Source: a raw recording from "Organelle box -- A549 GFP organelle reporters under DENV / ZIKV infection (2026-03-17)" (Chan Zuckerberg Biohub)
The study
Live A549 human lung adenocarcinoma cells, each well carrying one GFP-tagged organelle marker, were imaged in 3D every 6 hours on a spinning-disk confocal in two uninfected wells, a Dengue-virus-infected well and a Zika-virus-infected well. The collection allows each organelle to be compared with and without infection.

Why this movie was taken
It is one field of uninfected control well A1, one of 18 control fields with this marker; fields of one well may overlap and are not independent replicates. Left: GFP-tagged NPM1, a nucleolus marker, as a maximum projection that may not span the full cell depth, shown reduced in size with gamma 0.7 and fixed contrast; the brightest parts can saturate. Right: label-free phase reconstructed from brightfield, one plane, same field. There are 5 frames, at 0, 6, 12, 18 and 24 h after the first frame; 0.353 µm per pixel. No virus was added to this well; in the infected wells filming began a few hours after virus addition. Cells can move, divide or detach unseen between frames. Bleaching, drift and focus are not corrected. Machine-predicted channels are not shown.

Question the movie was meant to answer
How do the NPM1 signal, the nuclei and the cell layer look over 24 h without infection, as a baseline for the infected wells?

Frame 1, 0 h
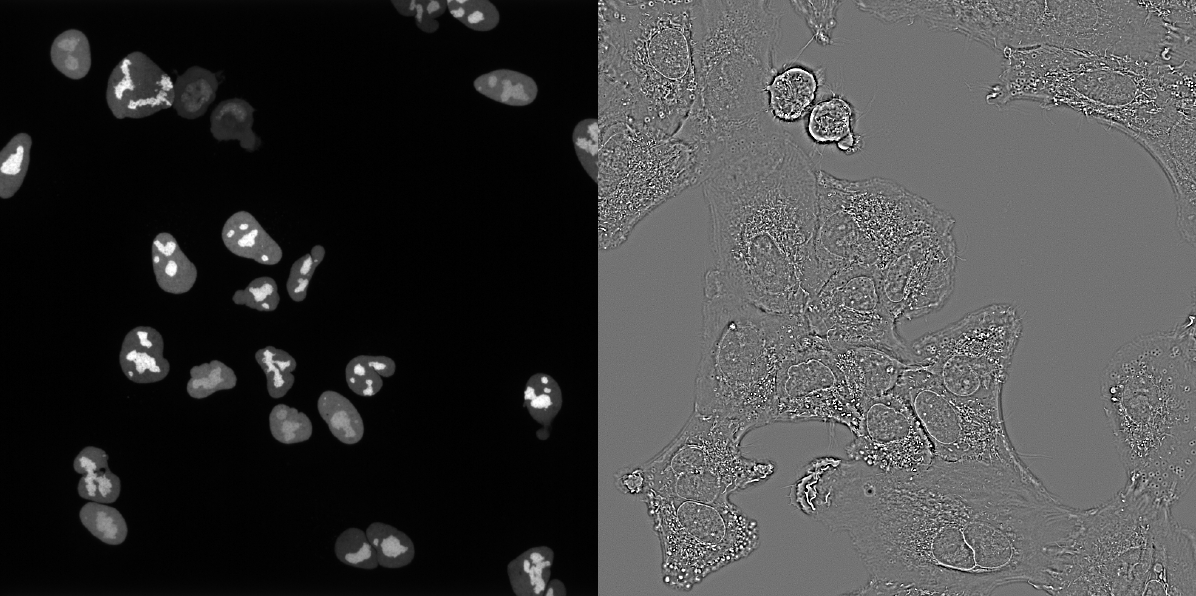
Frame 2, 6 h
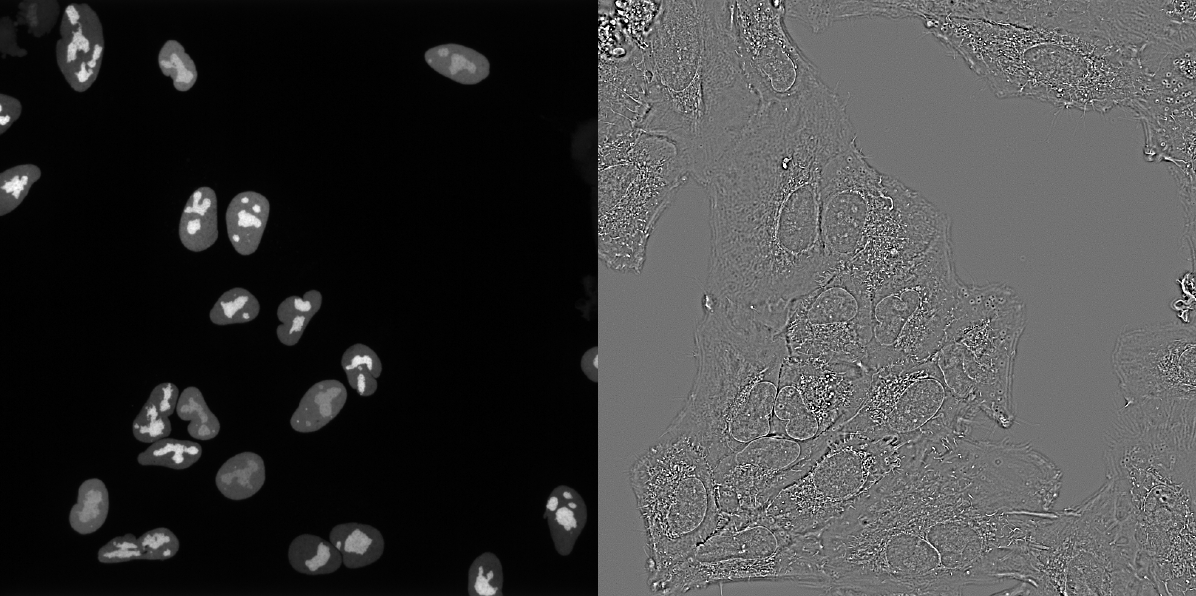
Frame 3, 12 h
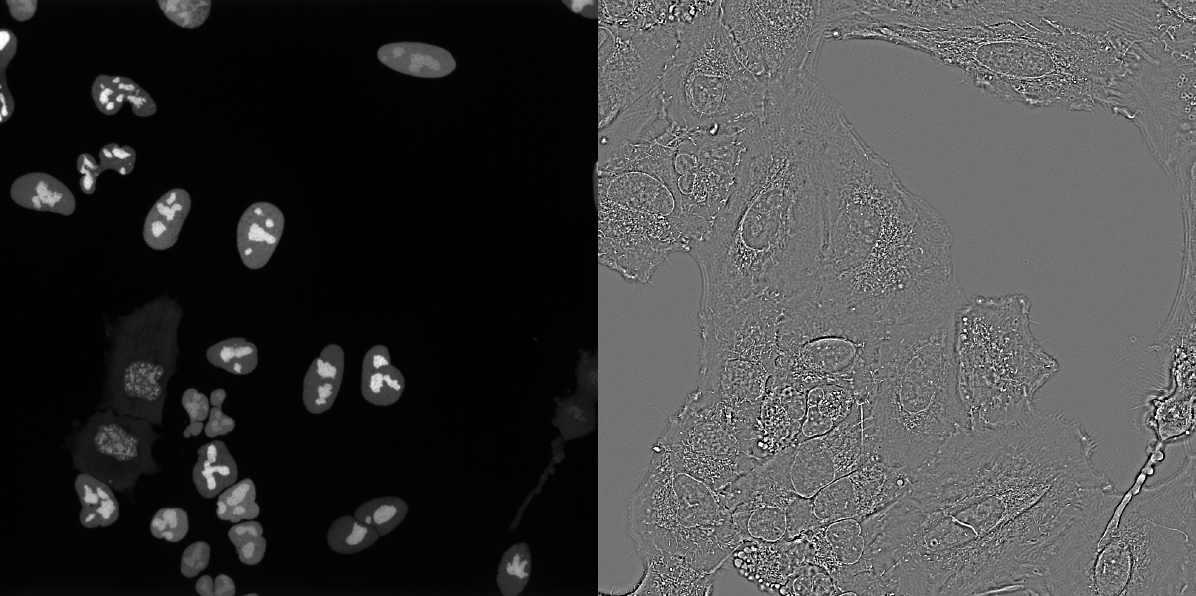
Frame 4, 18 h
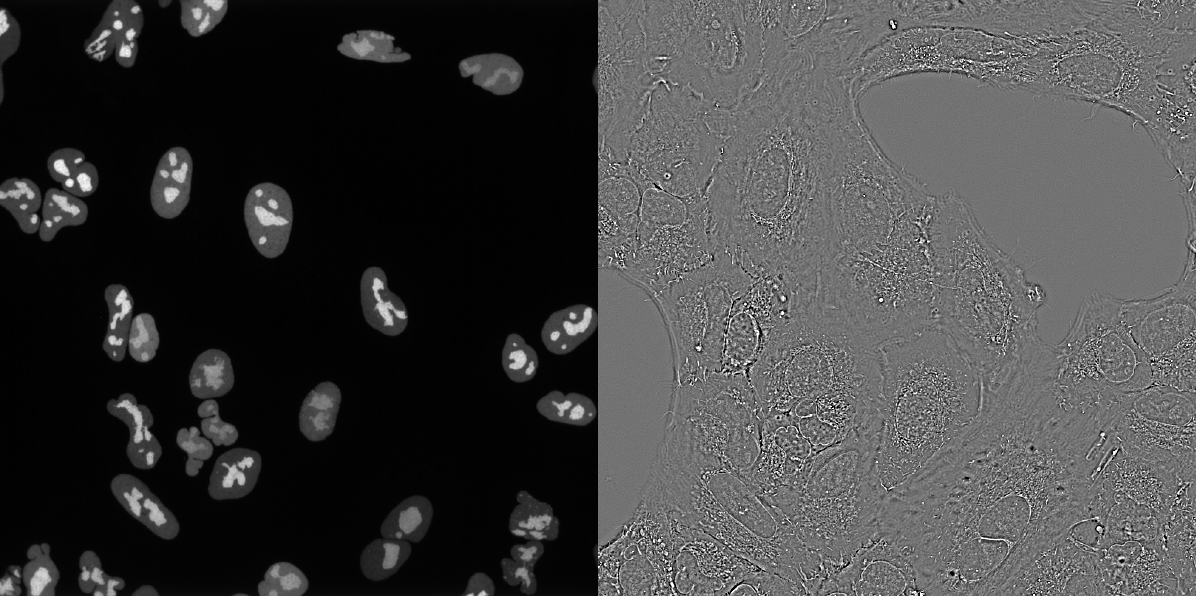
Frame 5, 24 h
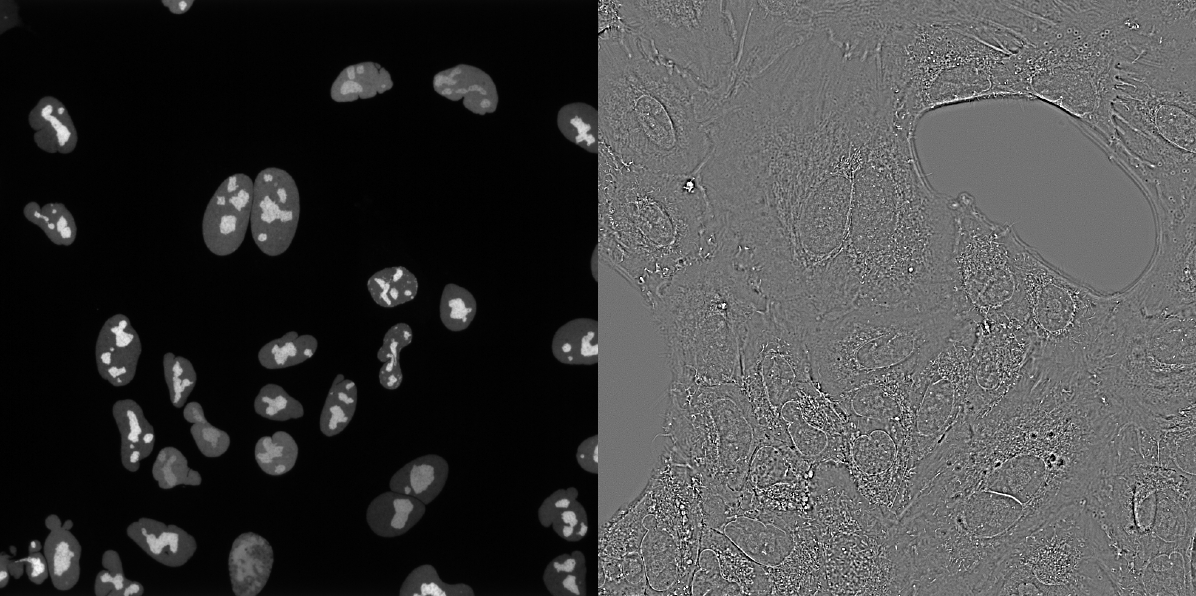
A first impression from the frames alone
Cells already spread flat while nuclear NPM1 is still granular and the cytoplasm still holds NPM1. Seen: both cells have broad, angular, spread outlines filled with faint NPM1. Each nucleus-sized area holds many fine granules, with gaps between them little brighter than the cytoplasm. No comparable spread cell appears in other frames. Known: after mitosis nuclear import usually recovers early, and NPM1 gathers via prenucleolar bodies. Inference: here spreading seems to have run ahead of NPM1 re-import and nucleolar assembly. Options are slow import of the GFP fusion, delayed Pol I reactivation, a defective nuclear envelope shared by sisters, or a mitosis with little rounding. The matched pair argues for a shared division.

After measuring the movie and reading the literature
Newly divided cells flatten before nucleoli reform
Two neighbouring cells that had probably just divided were already flat while the nucleolus protein NPM1 was still in small grains and partly outside the nucleus, and eight more cells in four of five other movies looked the same, so this is most likely a brief normal stage after division.

What could not be tested comes first: no division was filmed, frames are 6 h apart, and there is no envelope or chromatin marker and no untagged cell. The order of events below is therefore inferred from snapshots.

When a human cell divides its nucleoli dissolve. Nucleolar proteins partly coat the chromosomes and partly spill into the cytoplasm, then return and gather through prenucleolar bodies. The first reader saw two flat cells at 12 h in this state and asked whether spreading had run ahead of nuclear rebuilding.

The two cells are real. They are touching, angular and flat, with cytoplasmic GFP-NPM1 at about 30 units against about 1-3 around ordinary nuclei, and granular nuclei. One detail fails: the spaces between granules are about 3-4 times brighter than the cytoplasm, although maximum projection may inflate this. The nuclei are already concentrating NPM1.

The state repeats. Eight further flat cells in four of five other movies match it, in both control wells and the Zika well, and three movies show it as a pair. DENV_4 has only more advanced-looking cells. Among 17 other measured cells with bright cytoplasm, 13 were flat and four rounded or blebbing. In 21 control-movie cells the cytoplasm dims as nuclear bodies brighten and grow (Spearman -0.83 and -0.78). This looks like NPM1 draining from cytoplasm into nucleoli after division.

Evidence against a clean series: with the virus wells included the correlations fall to -0.69 and -0.61 (n=32). One Dengue-well cell has large bodies and cytoplasm of 22; three Zika-well cells have large nucleoli with cytoplasm of 11-14; two have smooth nuclei without bodies. Cells were picked by eye for visible cytoplasm.

The best reading, at about 90%, is normal early G1 in two sisters. That they share a division is inferred from contact and matching stage. A defective envelope, a Pol I delay in this pair or an odd mitosis is not needed. Slightly slow import of the tagged protein in every cell remains open. Experimental import block leaves NPM1 cytoplasmic hours after mitosis, but here the nuclei are enriched.

No paper accompanies the data. The nearest opened paper, PMC7397901, states both ingredients, cytoplasmic leakage and prenucleolar bodies; the main kinetic study could not be opened. What remains is only that these A549 cells can be flat while it happens. Its use is as a baseline: granular plus cytoplasmic NPM1 in a flat cell occurs in uninfected wells and should not alone be scored as a viral effect.

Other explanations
1. Slow import of the GFP fusion: about 6% as the main cause. A mild slowing in every tagged cell cannot be excluded; there are no untagged cells. Against a block: gaps are already about 3-4 times the cytoplasm.
2. Nuclear-envelope defect shared by the sisters: about 1%. Against: the state recurs in 8 cells of 4 other movies; nuclear enrichment. No envelope marker.
3. Pair-specific delay of Pol I: about 1%. Would not by itself explain cytoplasmic NPM1. Untested.
4. Mitosis with little rounding: under 1%. The division was not filmed; rounded cells with cytoplasmic NPM1 occur in frame 1.
5. Both cells entering mitosis: about 1%. Against: matched pair, small nuclei (about 123-138 µm2), flat shape. No chromatin stain.
6. Dying or infected cells, or artefact: under 1%. Uninfected well, normal neighbours.

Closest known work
Nearest opened: PMC7397901 (passages). It states that most nucleolar proteins leak to the cytoplasm in mitosis and that prenucleolar bodies form at the chromosome periphery in telophase. Same: both features. Differs: fixed cells, not A549, cell spreading not addressed in passages read.
PMC4032110 (opened, passages): NPM1/B23 in the chromosome periphery and nucleolar reassembly through prenucleolar bodies. Differs: HeLa, Ki-67 depletion.
PMC11429855 (opened, passages): NPM1 is cytoplasmic 5 h after mitotic exit when RanGAP1 or Nup93 is degraded. Same: post-mitotic cytoplasmic NPM1 depends on import. Differs: experimental block. Published version PMC12807859 opened.
PMC2172103 (Leung 2004, kinetics of nucleolar reassembly in live cells): not readable here, known by title only; the likeliest place for the timing.
Left as new: only that these A549 cells can be flat while this is unfinished, a detail I did not find stated.

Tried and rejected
First automatic outlines failed for seeds 2-5 and 9-11, and 25, so a check repeated the measurement; there seed 18 failed, seed 23 had too little cytoplasm, and outlines of 12, 28 and 30 remain imperfect. My first draft said advanced spread cells all had cytoplasm of 5-8; that was too narrow, since DENV_4 cells with large bodies have 13-22. It also said all five movies show the same state; DENV_4 does not. The patch finder picks up a brighter band at the lower image edge, ignored. Residence time: 20 of 685 nuclei would give 0.5-0.6 h for a 22-30 h cycle, close to the 19 cells above 20 units; nuclei are partly merged and cycle length is assumed, so this is a rough consistency check only. Parent and daughter tracking was left open. Searches on spreading time gave nothing relevant.

